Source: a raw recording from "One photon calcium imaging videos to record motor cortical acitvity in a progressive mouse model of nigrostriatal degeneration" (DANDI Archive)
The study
The authors follow activity in primary motor cortex (M1) of MitoPark mice, which gradually lose nigrostriatal dopamine neurons, and of control mice, recorded repeatedly at several ages during a reach-to-grasp task.

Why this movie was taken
It is one of many recordings in that series: control mouse ncb1830, 16-week age point, freely moving. Excitatory neurons express viral GCaMP6f (CaMKII promoter; brighter as calcium rises when a neuron fires). Cells are listed as layer 5 corticospinal, seen from the side through an implanted prism lens with a head-mounted one-photon microscope. Left: fluorescence with out-of-focus glow; any blood vessels look dark. Right: same field, local dF/F with field-wide changes removed, zeroed at each pixel's 25th percentile, black -0.4% to white +5.3%; active neurons flash as bright spots, but vessel edges can also show with motion or width changes. Recorded at 20 Hz, 7 raw frames averaged per movie frame (about 0.35 s), so brief events are blurred; 171 frames, 0 to 59.45 s, an excerpt from a longer session. No motion or bleaching correction; scale not recorded; the picture may be rotated or mirrored. Reach times are not given. The excerpt was not chosen for its content and may be uneventful.

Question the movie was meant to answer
Which neurons in this field show calcium changes during the session, when, and where?

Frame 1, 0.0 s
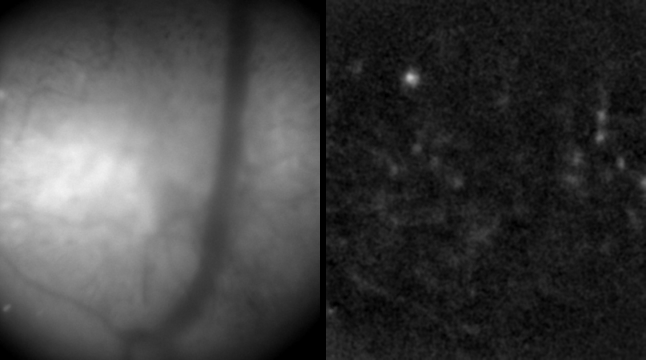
Layer 5 corticospinal neurons in M1 send axons to the spinal cord and help shape skilled forelimb movements such as the reach-to-grasp. When they fire, calcium enters through voltage-gated channels and GCaMP6f brightens within tens to hundreds of milliseconds, then fades over several hundred more, so a flash stands for a spike or burst rather than membrane voltage itself. This control mouse should have intact nigrostriatal dopamine neurons, giving a reference for how such cells behave before any loss; the excerpt asks which of them are active and when.

At this moment activity is sparse. One neuron, well away from the large vessel, is clearly above its own baseline, as a compact, soma-like spot. A looser group on the far side of that vessel is weakly raised, including two spots in line with a faint streak that could be a process, perhaps an apical dendrite seen side-on, though vessel-edge motion is not excluded for those nearest the wall. Most of the field is near baseline, so most labelled cells are either quiet or too dim to resolve. The bright diffuse patch in the raw fluorescence probably reflects dense expression and out-of-focus neuropil, and the broad dark vessel, blood absorbing light. One frame cannot show whether these cells are rising or decaying.

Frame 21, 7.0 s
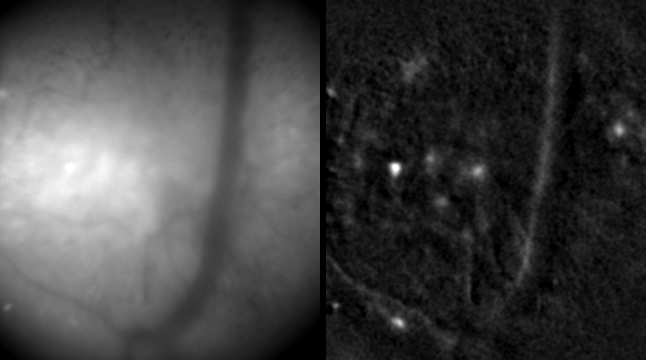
Activity in the layer 5 population passes between individual neurons rather than rising together. A neuron within the brightest tissue turns on by 2.4 s, reaches the display ceiling by 3.5 s and stays strong at 7.0 s, also showing in the raw fluorescence. GCaMP6f fades too quickly for one spike to hold it up this long, so the cell is probably firing repeatedly.

The first active neuron has faded, though signal reappeared close beside it. Across the large vessel, one cluster peaks near 1.4 s and has mostly waned before a neighbouring spot rises from 4.9 s. Its two aligned spots followed different time courses, the upper brightening while the lower faded, which favours separate cells over my earlier dendrite reading. By 5.9 s, neurons between the bright tissue and the vessel have joined in, with another by a thin vessel. Whether these cells follow movement is unknown.

The streak along the large vessel at 7.0 s, with a dark opposite flank and outlined smaller vessels, is probably brain motion, not firing.

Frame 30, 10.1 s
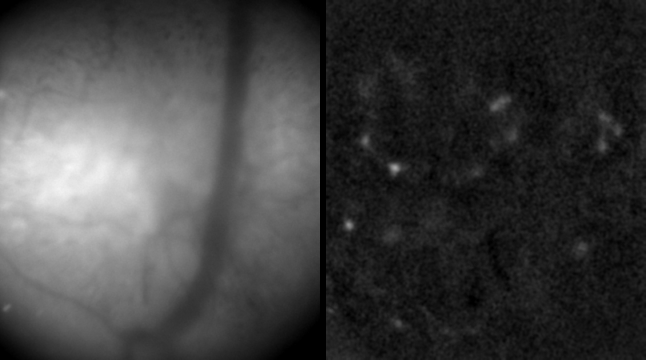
The active set of layer 5 neurons is turning over. The cell in the brightest tissue holds strong until about 8.4 s, then dims by 10.1 s without reaching baseline. A decline this gradual is slow for GCaMP6f clearing after one burst, so its firing is probably tapering. The neuron between that tissue and the large vessel and the one by the thin vessel also fade.

Others take over. A neuron nearer the large vessel is on by 9.1 s, with a weaker one beside it; its spot then lengthens, suggesting either an adjacent cell joining or signal in its proximal dendrite. Across the vessel, a second spot joins the first by 8.4 s and a third by 9.8 s. Two more cells light on the far side of the bright tissue, at 9.8 and 10.1 s. This staggering could reflect changing inputs or movement phase, but behaviour is unseen.

The vessel streak vanishes at 7.7 s, returns at 8.0 s and is nearly gone by 8.4 s, too fast for typical vessel dilation, supporting brain motion.

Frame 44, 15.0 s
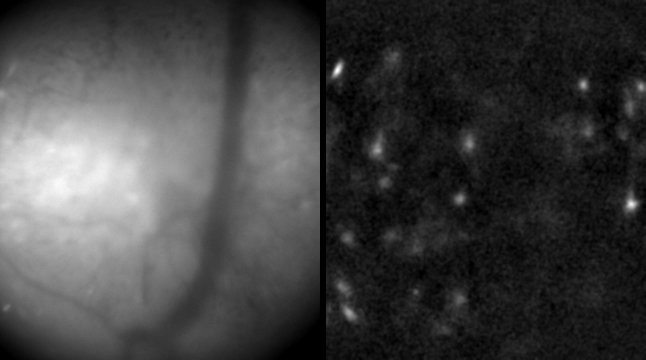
By 15.0 s more layer 5 neurons are active together than at any earlier moment I described, on both sides of the large vessel. A diffuse, weak rise at 10.8 s largely fades by 11.9 s, as one neuron in the brightest tissue strengthens. By 12.6 s a cell at that tissue's vessel-facing edge is strongly on and remains so to 15.0 s, dimming slightly, so it is probably firing repeatedly. Far across the vessel, a tight group peaks near 13.3 s and wanes while a neuron below it turns on by 14.3 s and brightens. A thin process rising from that soma could be its apical dendrite.

Several other cells join between 14.3 and 15.0 s. Shared input, perhaps around a movement, could recruit them, but chance overlap is possible and behaviour is unseen.

The vessel streak at 13.3 s again suggests brain motion; the strongest spots outlast it, which favours calcium signals.

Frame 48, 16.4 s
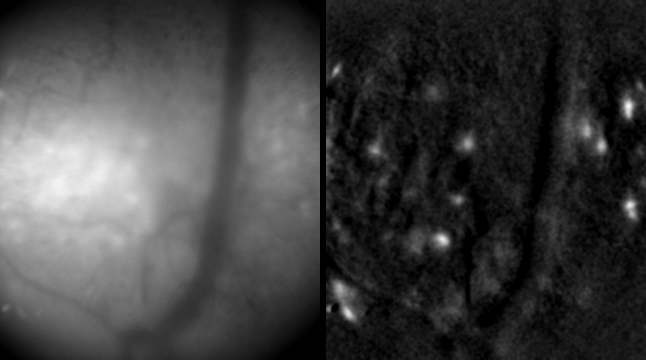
Layer 5 neurons are being recruited on both sides of the large vessel while others drop out, so the active set is turning over again. At the lower edge of the bright tissue, a neuron is faint at 15.4 s, clearly on by 15.7 s and strongest near 16.1 s. This fast rise suggests a burst. Across the vessel, a weakly active cell strengthens from 15.4 s as a neighbour switches on and overtakes it by 16.1 s; their different time courses suggest two cells. A neuron farther out also brightens, while the one above the pair fades. The strong cell below stays high, probably still firing.

Vessel outlines appear at 16.1 s and sharpen by 16.4 s, again suggesting brain motion. The new onsets precede it, so motion does not explain them, though it may affect the later dimming in the bright tissue and the lower cell's two-lobed shape. Firing before motion could reflect preparation for movement, but behaviour is unseen.

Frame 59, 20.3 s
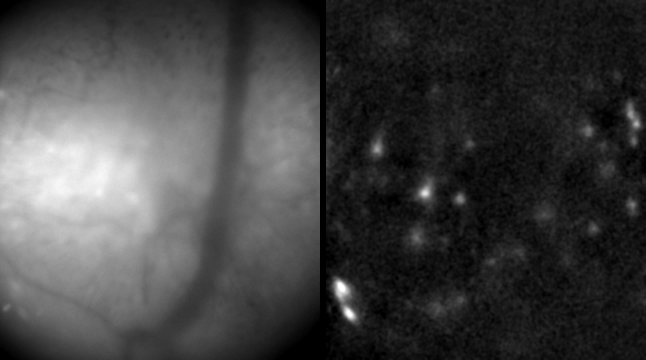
The layer 5 population keeps turning over, and by 20.3 s fewer neurons are strong than at 15.0 s. The cell at the lower edge of the bright tissue dims from 16.4 s to near baseline by 18.9 s, its signal halving within about one and a half seconds. That is near the fast end of the declines seen here, so calcium clearance after one burst could explain it without further firing. A neuron in the large vessel's bend flashes at 18.5 s and fades within about a second. Within the bright tissue another neuron appears by 18.9 s and strengthens to 20.3 s; the cell above it brightens again with a short tail, possibly its proximal dendrite. A third cell stays moderately active throughout, probably through repeated firing.

Across the large vessel, the neighbour that had overtaken its partner fades first, supporting two separate cells. By 20.3 s a weak new spot appears, and the outer neuron's signal becomes a short chain, from adjacent cells or one cell and its process.

Vessel outlines nearly disappear at 17.8 s, yet the lower outer cell keeps its two lobes, so motion is a less likely cause than I suggested. The paired spots at the field edge are also strongest without outlines, favouring calcium.

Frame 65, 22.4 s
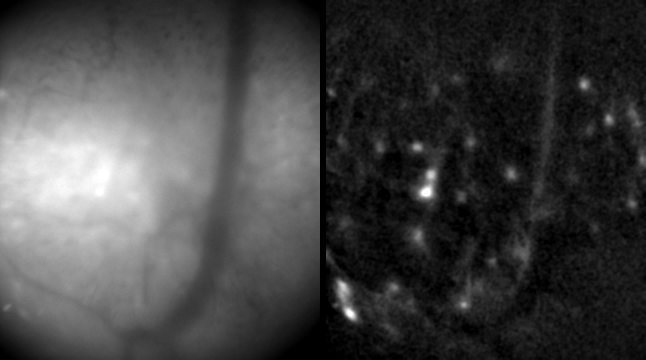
Layer 5 neurons are being recruited in staggered waves, and a new set has largely replaced the one at 20.3 s. Two cells near the large vessel's bend brighten by 20.6 s. The upper one, which also flashed at 18.5 s, peaks at 21.0 s and has mostly faded by 22.4 s, as expected for a brief burst followed by GCaMP6f decay. The lower one peaks at 21.7 s and is still clear at 22.4 s, where the edge of a thin vessel may add to its signal. Their onset precedes the vessel outlines, so motion is an unlikely cause.

In the bright tissue, the neuron that came on by 18.9 s holds steady, then strengthens from 21.7 s while a short tail on it resolves into a second compact spot that rises with it. A neighbouring cell now seems likelier than a dendrite alone, though a faint streak continues beyond it. The cell beside this pair fades. By 22.4 s a neuron above the pair, another toward the large vessel and two across it have brightened, while the outer chain weakens.

The vessel streak appears at 21.0 s, vanishes at 21.3 s and returns from 21.7 s, so some weak, short-lived spots and the dimming of the edge pair may reflect brain motion. Shared movement-related input is possible, but behaviour is unseen.

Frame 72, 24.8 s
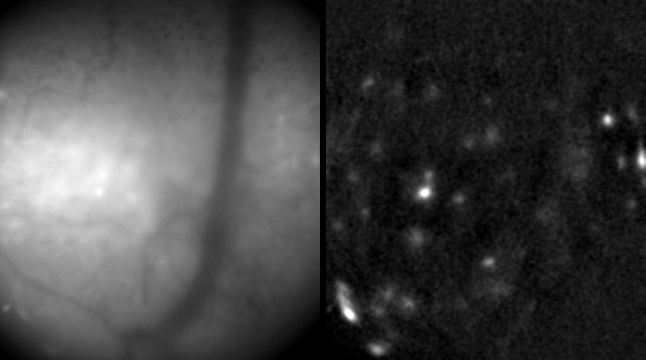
Layer 5 activity is narrowing to a few sustained neurons while others drop out. The lower cell of the bright-tissue pair stays strong throughout, probably through repeated firing, while its upper partner fades from 23.1 s. These different time courses further support two cells. The faint streak beyond them vanishes with the vessel outlines by 23.8 s, so it was more likely motion than the process I suggested.

In the large vessel's bend, the neuron that flashed at 18.5 and 21.0 s turns on sharply again by 23.1 s, peaks at 23.4 s and has about halved by 24.5 s. This is its third burst in about five seconds, so it probably fires in repeated short bursts rather than continuously. Across the vessel, one cell recruited by 22.4 s falls silent, while its neighbour stays strong and a cell at the field's edge brightens. Another cell below the paired edge spots strengthens from 23.8 s.

Broad, weak patches beside the large vessel are clear at 23.8 s and may be out-of-focus cells or neuropil. Brain motion appears to have settled as turnover continues, so motion alone does not explain it; behaviour remains unseen.

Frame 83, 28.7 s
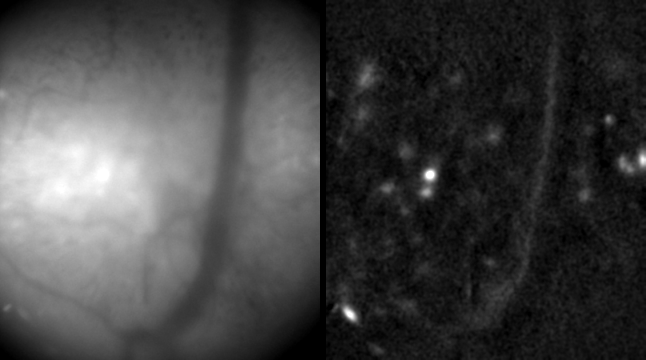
Firing passes between the two neighbouring neurons in the bright tissue. The lower cell dims gradually from 24.8 s, while its weak upper partner starts rising by 27.3 s, overtakes it by 28.0 s and reaches the display ceiling at 28.7 s, when it also stands out in the raw fluorescence. These opposite courses strongly support two cells. The upper cell's steep climb suggests accelerating firing, and the lower cell's slow decline suggests tapering.

The neuron in the large vessel's bend brightens yet again at 25.2 s, its fourth burst at intervals of roughly two seconds, before fading over about three seconds. Recurring input or an intrinsic tendency to burst could space its firing this way, but four events are too few to call it a rhythm. Across the vessel, one cell weakens while the inner neighbour of the strong edge cell, already weakly active, brightens from 26.6 s. One of the paired edge spots fades as the other persists, and the cell below them fades too.

The vessel streak returns faintly at 28.3 s and clearly at 28.7 s, after the upper cell's onset, so brain motion does not explain that rise. Weak spots newly visible beside the pair are less certain.

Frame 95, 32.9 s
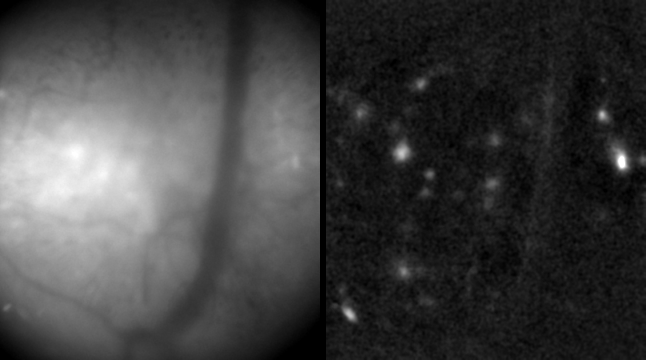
The layer 5 population dips to a quieter state around 30.8 s, then a new set of neurons is recruited. The two paired cells in the bright tissue now fade together, the upper one over about four seconds, slowly enough to suggest tapering firing rather than decay after a single burst. Their earlier opposite courses still favour two cells.

From 31.1 to 31.5 s, several neurons switch on on both sides of the large vessel. One between the bright tissue and the vessel is brightest at 31.5 s and fades by 32.9 s, as a short burst would, while another below it rises. A neighbour of the pair, weakly active since 28.7 s, climbs after 31.5 s and now stands out in the raw fluorescence. Across the vessel, one edge cell fades as its inner neighbour intensifies, with an extension that could be an adjacent soma or proximal dendrite.

The vessel streak is gone at 30.1 s and returns only faintly around 32.2 s, so brain motion is unlikely to explain this recruitment. Shared input is possible, but behaviour is unseen.

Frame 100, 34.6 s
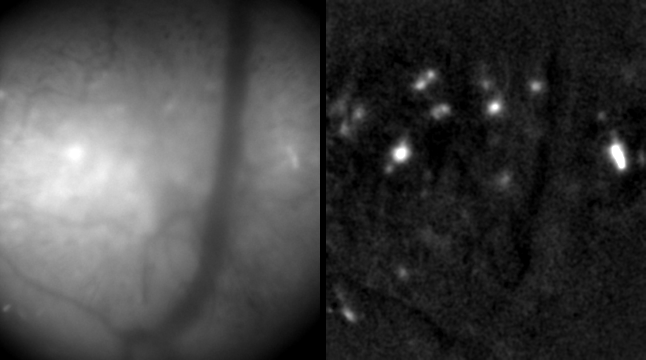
A new group of layer 5 neurons switches on between the bright tissue and the large vessel, after the weaker cells there fade by 33.6 s. One neuron starts to rise at 33.9 s and keeps climbing to 34.6 s, when it also shows faintly in the raw fluorescence, so its firing is probably building over several spikes. A two-lobed spot nearer the bright tissue appears at 33.9 s and then levels off. A cell beside the large vessel is clear by 34.3 s, as is a pair above the bright tissue. This close timing could reflect shared input, but behaviour is unseen.

The neighbour of the earlier bright-tissue pair strengthens from 33.6 s. Across the vessel, the inner edge cell's extension reaches the display ceiling while the cell above it fades; an adjacent soma or proximal dendrite remains possible.

The large vessel darkens along its length at 33.9 s because the tissue shifts sideways; its width stays the same, so the vessel is not dilating. Because many onsets coincide with this motion, it could contribute to weak or doubled spots, but it explains the steadily climbing neuron less well.

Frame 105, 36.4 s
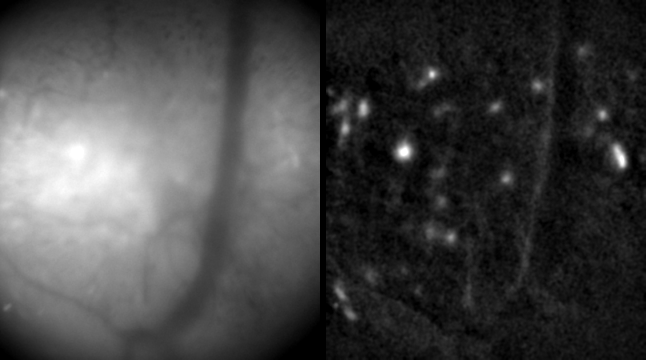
Layer 5 recruitment is shifting from the neurons between the bright tissue and the large vessel to cells around them. The steadily climbing neuron peaks at 34.6-35.0 s, then declines over more than a second, probably GCaMP6f decay with a few trailing spikes. The two-lobed spot beside it also weakens, while a neuron below strengthens to about 35.7 s.

New activity begins at the lower edge of the bright tissue as a faint haze at 35.0 s and resolves into several weak spots by 36.0 s, perhaps neighbouring somata partly out of focus. A group on the tissue's far side brightens by 35.3 s, and across the vessel the cell above the strong edge cell climbs to 35.7 s. In the pair above the bright tissue, the lower spot fades while the upper holds, favouring two cells.

The bright-tissue and edge cells stay strong, probably through repeated firing. The vessel's darkening fades and its bright edge appears only at 36.4 s, after these onsets, so motion explains them poorly. Behaviour remains unseen.

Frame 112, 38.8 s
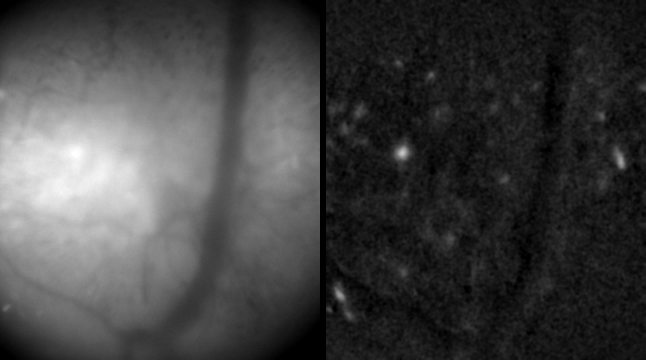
The layer 5 population is settling into a quieter state, quieter than the lull around 30.8 s. Most neurons recruited since 33.9 s fade together over about two seconds, including those between the bright tissue and the large vessel, the group on the tissue's far side and the upper cell of the pair above it. The fastest of these signals halve in about a second, as after a burst that simply stops; the slower ones take two seconds or more, so some cells probably taper off, perhaps as a shared drive declines. The strong bright-tissue neuron dims but stays the most active, and the strong edge cell across the vessel weakens too.

A few cells go against the trend. One neuron near the earlier climbing cell is clear at 37.8 s and nearly gone by 38.5 s, as a brief burst would be. Below the bright tissue, a haze at 37.8-38.1 s gives way to a weak spot, possibly a partly out-of-focus soma.

The vessel streak peaks at 36.7 s and is nearly gone by 37.8 s, while the decline continues, so motion alone does not explain it. The vessel's darkening at 38.8 s is renewed motion, since its width is unchanged.

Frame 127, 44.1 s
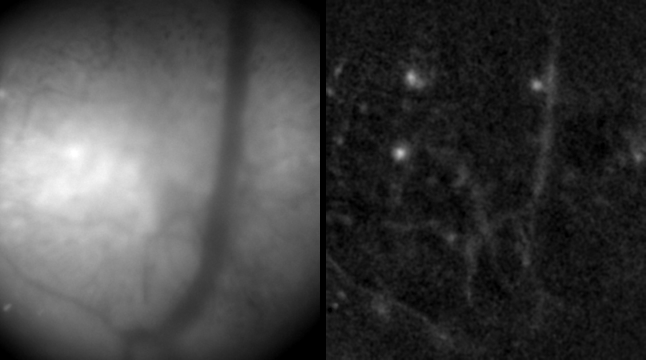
The quiet spell ends as layer 5 neurons are recruited again, then activity narrows to a few cells. By 39.9 s, neurons light beside the strong bright-tissue cell, below it and next to the large vessel, while the edge cell across the vessel gives way to a weaker chain, from neighbouring somata or a process. A cell at the opposite edge of the field, also strong near 14.7 s, peaks at 40.9 s. Most of these fade by 42.3-43.4 s. The bright-tissue cell, which I described as dimming, recovers by 39.9 s and stays raised, with partial dips, to 43.4 s, probably through renewed repeated firing, then weakens.

New cells take over. The upper one beside the vessel is weak at 39.9 s and strongest at 43.0 s; it persists at 42.3 s with almost no vessel streak, favouring calcium. Above the bright tissue, a compact spot brightens by 43.0 s, becomes a crescent as a second spot rises beside it, and by 44.1 s the second is the brighter. Both lie at sites that lit separately earlier, so two adjacent cells firing in turn explain the crescent better than one soma with a dark nucleus.

The branching network at 44.1 s follows vessels, so it probably reflects brain motion rather than active dendrites, and could contribute to the late dimming.

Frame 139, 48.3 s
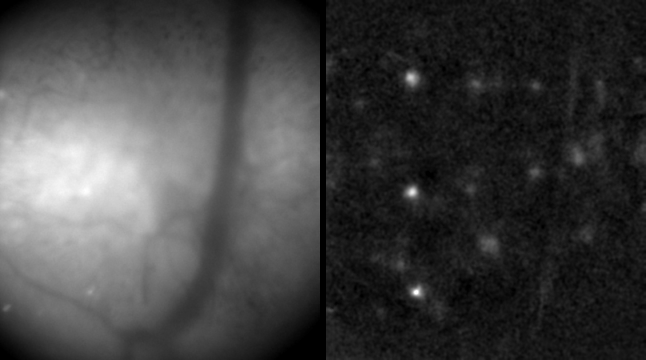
Layer 5 neurons are recruited during the strongest brain motion of this stretch, and then a different set takes over. At the vessel-facing edge of the bright tissue, a cluster turns on by 44.8 s and is strong by 45.5 s. Motion outlines vanish by 46.2 s, yet the cluster remains as compact spots that fade by 47.6 s, favouring calcium signals in neighbouring somata. Recruitment around a movement is possible, but behaviour is unseen, and motion may have distorted the cluster's early shape.

A neuron near the thin vessel below the bright tissue is on by 45.5 s, peaks at 46.2 s, dips by 47.2 s and climbs again by 47.9 s, also standing out in the raw fluorescence, so it is probably firing in repeated bouts. The earlier strong bright-tissue cell fades by 46.2 s, and a different one below it climbs steeply from 47.6 s, suggesting a burst. The cell above the bright tissue returns alone as a round spot at the site that brightened second at 44.1 s, while its neighbour stays dark, which supports two adjacent cells behind the earlier crescent. A broad spot toward the large vessel is probably an out-of-focus soma.

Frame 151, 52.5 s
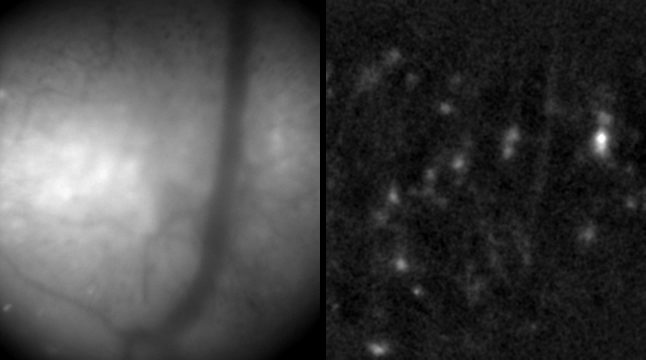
Layer 5 activity shifts from the three neurons strong at 48.3 s to a sustained cell across the large vessel. The steeply climbing bright-tissue cell falls to about half its peak by 49.0 s and is weak by 50.0 s, fitting a brief burst and GCaMP6f clearance. The cell above it fades more slowly, and the thin-vessel neuron stays strong to 50.4 s before tapering.

Across the vessel, the new cell appears by 49.0 s, is strong from 49.7 s, dips partly near 51.6 s and is brightest at 52.5 s, when it also stands out in the raw fluorescence, so it is probably firing repeatedly, in at least two bouts, as its inner neighbour fades. A streak above it at 49.7 s gives way to a compact spot that persists without vessel outlines, favouring an adjacent soma or proximal dendrite over motion alone.

Vessel outlines are strongest at 49.7-50.4 s, making weak spots then less certain. After they subside, new cells emerge in and below the bright tissue, and a two-lobed spot appears toward the vessel by 52.5 s, perhaps neighbouring somata.

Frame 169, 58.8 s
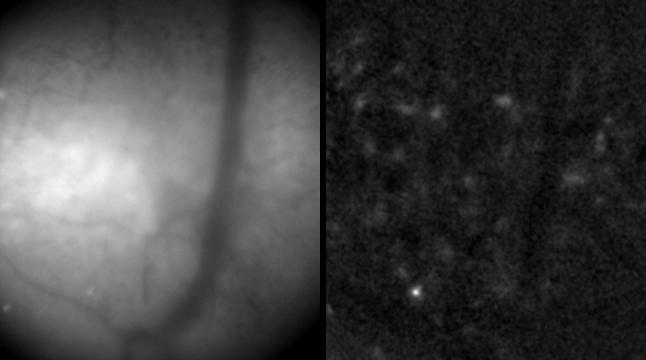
The layer 5 population quiets as its dominant neurons wind down, without falling fully silent. Across the large vessel, the strong cell stays near its peak to about 54.2 s, then dims steadily and is faint by 58.8 s, too slowly for GCaMP6f clearance after one burst, so its firing is probably tapering. The spot above it brightens separately by 53.5 s, while the main cell is already high, favouring an adjacent soma over a dendrite. Vessel outlines are strongest at 52.8 and 53.9 s and have largely gone by 55.6 s, yet the decline continues, so motion alone does not explain it.

Smaller recruitments pass through. Neurons between the bright tissue and the vessel fade by 55.6 s, one beside the vessel is clearest at 56.7 s, as in a brief burst, and weak cells above the bright tissue take turns to 58.8 s.

The brightest late spot, below the bright tissue, is the thin-vessel neuron that was strong from 45.5 to 50.4 s. It brightens again by 54.6 s, fades to 57.7 s and brightens once more by 58.4 s. Its speck in the raw fluorescence brightens and dims in step, and the last rise comes with little motion, so renewed bursts of firing explain it better than debris or a shift of focus. Behaviour remains unseen.

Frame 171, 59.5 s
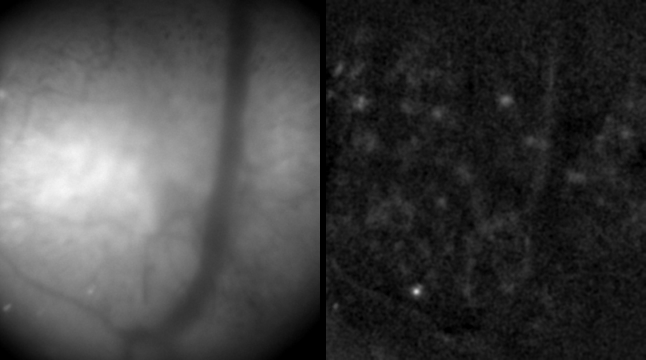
The layer 5 population ends the excerpt in a quiet state, with one neuron still clearly raised and a few others weakly active. The thin-vessel neuron below the bright tissue remains the brightest at 59.1 and 59.5 s, after its latest rise at 58.4 s, and its compact spot holds its place and brightness as vessel outlines surge and then largely subside, favouring calcium over motion. The neuron above and beyond the bright tissue, toward the large vessel, also keeps its signal as a compact, rounder spot at both times, which likewise favours calcium in one soma. Two neighbours above the bright tissue dim slightly, and a weak cell across the vessel stays much the same.

Faint spots beside the vessel and at the bright tissue's edge are visible at 59.5 s, but they follow brief brain motion, so new firing is uncertain. The interval is too short to show whether another recruitment is beginning, and behaviour is unseen.

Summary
Layer 5 corticospinal neurons carry M1 output to the spinal cord. Their firing admits calcium, which brightens GCaMP6f, so the movie gives slow, indirect readouts of spiking. Activity was sparse at 0.0 s, then passed among small, changing sets of neurons on both sides of the large vessel. The most cells were active together around 16-17 s and again around 35-36 s. Quieter spells followed near 30.8 s and 38.8 s, and the excerpt ended quietly at 59.5 s.

Some cells flashed briefly, as after a burst, their signals halving in about a second. One in the large vessel's bend did so four times, at 18.5, 21.0, 23.4 and 25.2 s. Others stayed bright for many seconds, probably through repeated firing: a bright-tissue neuron from about 2.4 s to 10 s, one of the paired field-edge spots from about 14 s to 34 s, another bright-tissue neuron from about 32 s to 45 s, and a cell across the vessel from 49.7 s to about 54 s. The thin-vessel neuron below the bright tissue fired in bouts between 45.5 s and 52 s and again at 54.9 s and 58.4 s. Vessel outlines came and went as the tissue shifted sideways, and made weak spots less certain.

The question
Partly answered. The movie shows where and roughly when individual neurons change calcium. The best cases are compact spots also seen in the raw fluorescence: the bright-tissue neuron at 32.9 s and 44.1 s, the inner edge cell across the vessel at 32.9 s, and the thin-vessel neuron, almost invisible before it fires. The isolated neuron at 0.0 s and the several cells at 16.4 s are clear in dF/F, though motion accompanies the latter.

Weak spots at 44.1 s and 59.5 s, and those near vessels or the permanent speck at the field edge, are less certain. Removing field-wide changes may hide shared activity, and averaging blurs spike timing. A slow decline can be tapering firing or slow calcium clearance. Without reach times or another age or genotype, the movie cannot link firing to reaching or dopamine loss.

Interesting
1. Two neighbouring bright-tissue neurons trade activity from 24.8 s to 28.7 s. This could mean different inputs or local inhibition, but the same two rose together from 21.7 s to 22.8 s, which argues against simple, constant mutual suppression. I am fairly confident they are two cells. Cell-by-cell source extraction over the session, then two-photon imaging while silencing interneurons, would test it.

2. A neuron at the same site is active at 0.0, 44.1, 48.3 and 53.9 s, another bursts about every two seconds, and others stay on for many seconds. Cells may differ in firing pattern or be recruited repeatedly by one behaviour. That the spots are the same cells is likely but unproven. Motion-corrected tracking aligned to behaviour video would test this; electrophysiology would separate firing from slow calcium clearance.

3. Several onsets precede vessel outlines (15.7 s before 16.1 s; 20.6 s before 21.0 s; 27.3 s before 28.3 s). Firing may prepare movement, but others coincide with or follow motion, and the few shifts in one minute cannot rule out chance, so confidence is low. Head accelerometry and shuffled-time tests over the full session could decide.

